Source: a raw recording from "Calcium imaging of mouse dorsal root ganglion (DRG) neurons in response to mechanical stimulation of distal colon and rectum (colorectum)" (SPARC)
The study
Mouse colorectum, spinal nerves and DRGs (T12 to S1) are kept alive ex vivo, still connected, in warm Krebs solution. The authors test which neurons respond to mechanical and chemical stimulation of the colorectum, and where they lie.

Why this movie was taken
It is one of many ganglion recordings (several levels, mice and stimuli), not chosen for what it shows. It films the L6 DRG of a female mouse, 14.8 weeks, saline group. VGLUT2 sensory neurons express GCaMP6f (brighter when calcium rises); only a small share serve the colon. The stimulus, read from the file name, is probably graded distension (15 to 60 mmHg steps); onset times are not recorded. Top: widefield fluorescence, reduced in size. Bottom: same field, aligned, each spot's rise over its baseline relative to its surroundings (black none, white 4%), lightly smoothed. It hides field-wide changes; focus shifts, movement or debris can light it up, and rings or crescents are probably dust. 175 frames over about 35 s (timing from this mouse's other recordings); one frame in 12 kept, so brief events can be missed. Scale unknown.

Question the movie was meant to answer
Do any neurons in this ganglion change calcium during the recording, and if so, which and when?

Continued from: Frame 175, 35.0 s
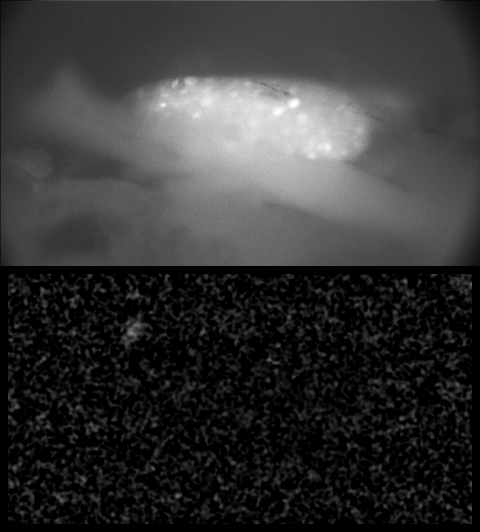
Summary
Sensory neurons in the L6 ganglion carry spikes from peripheral endings toward the spinal cord. Spikes that invade a soma open calcium channels, and GCaMP6f reports the calcium entry until it is cleared.

While the ganglion lay still, the neuron just interior to the bright upper soma rose to a peak at 4.2 s, and one beside the dark strands fired at 4.6 and 6.2 s. The ganglion was then displaced four times, from about 6.4 to 11.2, 13.0 to 17.8, 19.4 to 24.2 and 25.8 to 31.0 s, each time further: about a twentieth, a sixth, two fifths and three quarters of a soma's width. Earlier work from this laboratory distended the colorectum in four 5 s steps, 15 to 60 mmHg (PMC6513768). Another distension recording of this L6 ganglion, and one of an S1 ganglion, show the same four-step movement; the mucosal shear recording of this field does not. The displacements therefore probably mark the pressure steps.

Two neurons, on the upper edge and near the lower cluster, were active in the first three steps and quiet soon after each release. In the fourth, large displacement allowed only weak signs of firing. After 31.4 s the ganglion was quiet.

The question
Yes, some neurons change calcium. The best cases are the upper-edge neuron (about 8 to 11, 13 to 18, 19.5 and 24.1 s) and the one near the lower cluster (7 to 11.5, 13.3, 14.7 to 16.5 and 20 to 24.5 s): both are clear at 9.9 and 24.3 s, and absent at 0.0, 12.3 and 35.0 s. Their rises of 3 to 5% exceed what the first two shifts could cause, so they are probably distension-driven from the lowest step. The evidence is modest: four steps, and a chance of about 2 to 5% that activity shifted in time would fit as well. The neuron between the bright upper soma and the lower-cluster end (9.5, 14.5 and 17.7 s) and the one at the opposite end (7.8 s) are also probable. The two early neurons fired before any displacement, and the interior one again at 25.5 s between steps. The middle spot at 12.9 s is doubtful. Signals from 25.9 to 31.0 s are mostly displacement (26.4 s). Pressure was not recorded, and colonic identity is inferred, not shown.

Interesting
First, the two best responders differ. In the shear recording of the same field, made without such displacement, the upper-edge soma was active but the one near the lower cluster stayed silent. In other work, low-threshold muscular afferents answer distension alone and muscular-mucosal afferents answer both stimuli (PMC6513768), so these could be one of each. Confidence is moderate for the pattern and low for the classes, since the upper-edge cell might also be spontaneously active and a pull on the nerve might itself excite axons. Full-rate traces aligned to pressure, and the same pull without distension, would test it.

Second, their firing within a step was uneven and often out of phase: in the third step the upper-edge neuron fired at the start, paused, and resumed late, while the other built slowly. Different adaptation, separate receptive fields or local gut contractions could explain this. Confidence is moderate in the pattern, low in the cause. Gut video with simultaneous recording would help.

Third, the brightest resting somata showed no convincing transients. They may hold more indicator or high resting calcium, be damaged, or not be stimulated. The upper one is clipped at the top of the brightness scale here, which could hide a rise. Confidence in its silence is therefore low. Unclipped data and electrical nerve stimulation would settle it.

